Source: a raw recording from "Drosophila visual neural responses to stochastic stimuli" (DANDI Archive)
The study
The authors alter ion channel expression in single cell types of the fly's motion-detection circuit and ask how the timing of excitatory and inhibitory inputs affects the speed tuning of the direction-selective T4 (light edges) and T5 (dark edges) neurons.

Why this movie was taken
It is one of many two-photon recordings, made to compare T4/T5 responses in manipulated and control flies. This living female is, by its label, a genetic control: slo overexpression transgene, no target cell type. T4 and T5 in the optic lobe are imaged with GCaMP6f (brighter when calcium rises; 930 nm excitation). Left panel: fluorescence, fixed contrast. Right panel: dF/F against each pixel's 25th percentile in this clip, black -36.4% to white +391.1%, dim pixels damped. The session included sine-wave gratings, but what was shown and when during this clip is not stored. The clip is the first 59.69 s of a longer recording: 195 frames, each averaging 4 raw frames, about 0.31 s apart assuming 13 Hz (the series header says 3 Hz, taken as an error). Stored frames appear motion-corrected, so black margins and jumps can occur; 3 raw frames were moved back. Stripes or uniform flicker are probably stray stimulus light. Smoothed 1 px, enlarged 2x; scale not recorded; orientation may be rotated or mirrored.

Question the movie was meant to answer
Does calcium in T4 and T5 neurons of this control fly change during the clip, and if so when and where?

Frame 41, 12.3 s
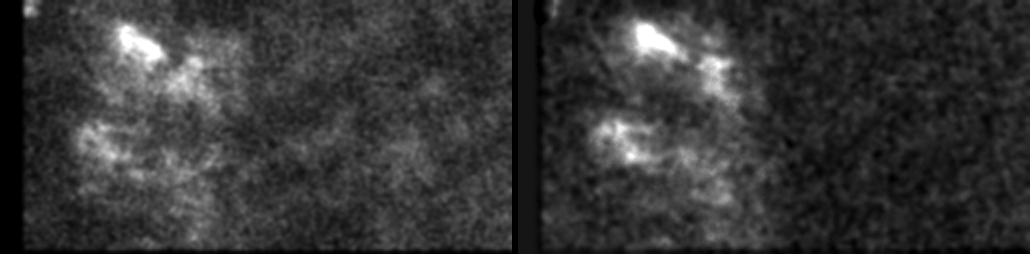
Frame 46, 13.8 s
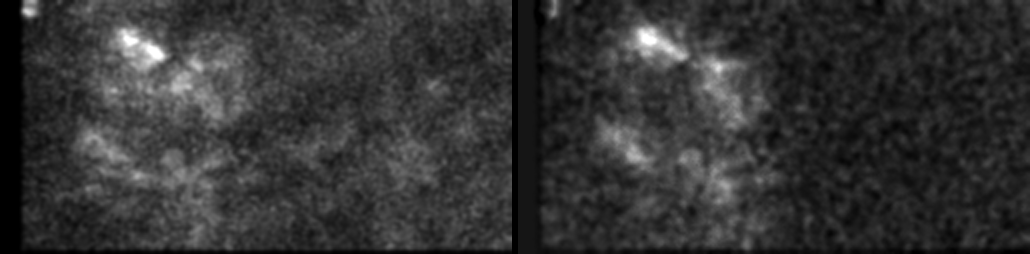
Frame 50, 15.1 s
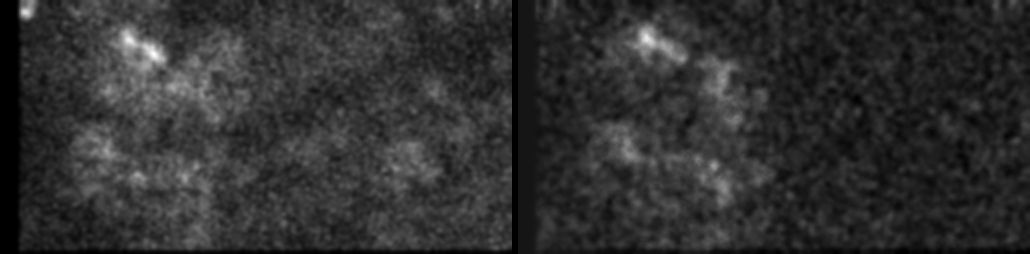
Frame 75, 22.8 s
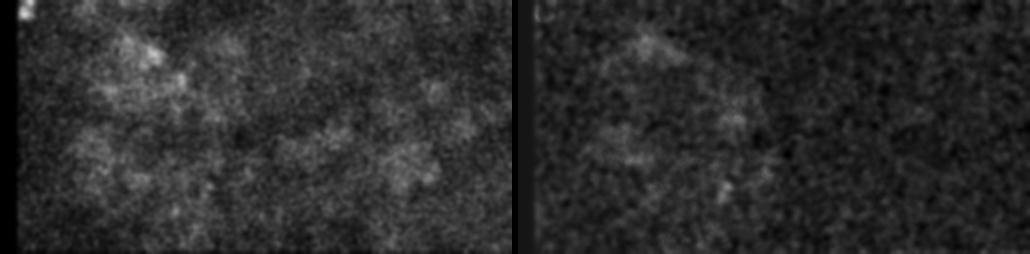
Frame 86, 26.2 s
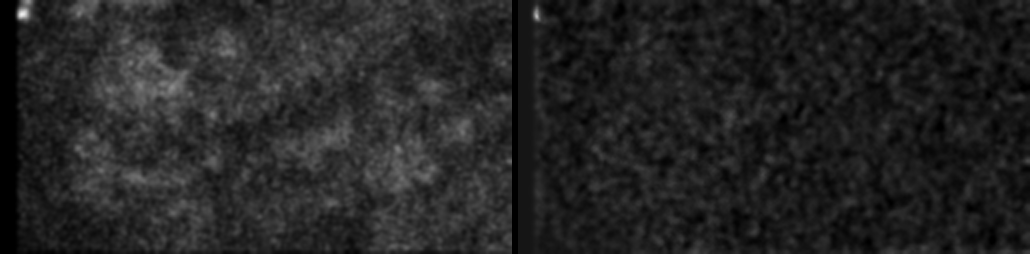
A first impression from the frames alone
Each activity shift during a sustained response is followed about 12 s later by a brief wave in the same direction. Seen: activity shifts toward the quiet side at 12.3-12.9 s and a brief wave crosses the same way at 23.7-24.9 s. In the next cycle it shifts away from the quiet side at 34.5-35.1 s and a brief wave goes the same way at 46.5-47.7 s. The start-to-start gaps are about 11.4 and 12.0 s, steadier than the gaps from response onset to shift (about 4.3 and 2.5 s) or onset to wave (about 15.7 and 14.5 s). Inference: shift and wave are paired sweeps, perhaps a bright and then a dark edge over a retinotopic map, with direction alternating each cycle of about 24 s. The sustained onset would then be a separate event, such as stimulus appearance or a luminance step. If so, the third cycle should shift toward the quiet side near 59-60 s, which the late-filling band at the clip's end weakly fits, with a wave in that direction near 71 s.

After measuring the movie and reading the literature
Paired calcium sweeps look like shared moving edges
Brief waves of calcium cross the fly's motion-detecting cells in pairs about 12 seconds apart, at nearly the same times in all six flies examined, most simply because a bright edge and then a dark edge crossed the screen in the same direction.

The decisive records, the stimulus log and the later part of the recording, are not available, so the cause below is inferred.

T4 and T5 cells report moving light and dark edges, and neighbouring cells look at neighbouring points in space. A moving edge should draw a moving band of calcium over the tissue. That is very probably what this finding describes.

The observation holds. In the main movie four sweeps form two pairs. Peaks run from far left to right band at 11.7-12.6 s and 24.0-24.9 s, and back at 34.5-35.4 s and 46.8-47.7 s. Latency correlates with horizontal position at +0.64, +0.92, -0.63 and -0.76. The gaps within pairs are about 12.3 and 12.0 s, though from only 10 and 28 shared tiles. The end of the third event coincides with a brain jump at 35.4-35.7 s; its first steps precede it. Averaging four raw frames coarsens latencies but cannot reverse their order.

The best test is other animals. All five opened share the timing: their mean correlation with the main fly, 0.64, exceeds every one of 5,000 random shifts. Directions match in five of five for events 1, 3 and 4 and four of five for event 2. Tile-level matching is weaker: both pairs pass in three of five, and tile-level reversal between cycles is clear in three of five. A process private to one fly cannot give common timing; a shared stimulus can.

The dimmest pixels hint at which stimulus. Their brightness rises from about 8 s, holds, falls from about 20 s and repeats, and the rise does not grow with local baseline. I infer stray light from a screen filled by a bright edge, then cleared by a dark edge travelling the same way. Against this, fits to the ramps were unstable in some flies, my tile selection biases that slope, and out-of-focus calcium may contribute. If right, the scheme also explains why onset-to-shift delays differ between cycles while the 12 s gap does not: edges enter from opposite sides. The onset would be the edge entering, not a separate step.

The forecast of left-right alternation is not supported: horizontal order near 58 s is mixed among flies. A vertical sweep is possible but untested.

The source paper could not be opened. The nearest paper opened, PMC13211874, describes moving ON and OFF edges in four directions at the start of T4/T5 recordings, and PMC5582866 covers edge responses and retinotopy. The observation is sound and the reader's core idea good, but the biology is ordinary; what remains is practical, a partial reconstruction of an unstored stimulus.

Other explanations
1. Spontaneous wave within this fly: about 1%. Against: common timing in 6 of 6 flies, above all 5,000 shifts.
2. Brain motion: under 3% for the set. For: the jump at 35.4-35.7 s. Against: no jump at the other three events; same x direction for event 3 in 5 of 5 other flies.
3. A bar or patch of fixed width passing twice, or dark edge before bright: about 18% together. For: no log; many tiles answer both passes (overlap up to 0.82 of the smaller set). Against: the ramps fit a screen that fills, holds and clears.
4. Stray light alone forming the waves: about 3%. Against: the waves are patchy and follow tissue.
5. Simple left-right alternation every cycle (the first reader's forecast): about 10%. The third-cycle x order is 0.06 in the main fly and 0.33, -0.55, 0.69, -0.04, 0.13 in the others, so a repeat of event 1 is not shown. A vertical sweep is possible but untested: y order is also weak, and the clip ends during the sweep.

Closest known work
PMC13211874 (opened), the nearest: T4/T5 recordings always started with ON and OFF edges moving in four directions, used to pick T4 and T5 terminals. Same: cell types, indicator, an edge probe at the start. Differs: another laboratory; edges at 20 degrees/s in pseudorandom order; no travelling wave or 12 s pair in the passages read. Left as new: only the recovery of likely stimulus timing from these pixels.
PMC5582866 (opened): T4/T5 direction selectivity to gratings and ON/OFF edges, and retinotopic neuropils; no travelling wave in the passages read.
PMC5047565 (opened): maps of T4/T5 terminals responding to different directions of grating motion; not sequential latency.
PMC9474608 (source paper): could not be opened.

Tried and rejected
Motion: quiet-side registration, rejected except at 35.4-35.7 s.
Chance latency: event-free windows gave 0-8 tiles in the main fly, but up to 142 in 15983351 (27-30.6 s, separate response), 38 in 15982636 (which has blanked frames) and 28 in 15983368 (15-18.6 s, rho_x -0.74), so some other activity also has ordered latency.
Onset order at 8, 32 and 57 s: inconsistent. With a wider window event 1's x order is weak in 15982612 (0.03) and 0.23-0.58 in the others, because onset activity mixes in.
Polarity from which tiles respond: overlap 0.1-0.9, cannot separate T4 from T5.
Sweep limits by trapezoid fit: unstable.
Display and averaging: each frame averages 4 raw frames (0.31 s), which coarsens latency to a few steps but cannot create opposite orders. The dF/F baseline and clipping cannot either, since latencies were taken from the fluorescence panel. Motion correction could produce only the 35.4-35.7 s part. The excerpt stops at 59.7 s, so the third cycle is cut and the 71 s forecast is untestable.

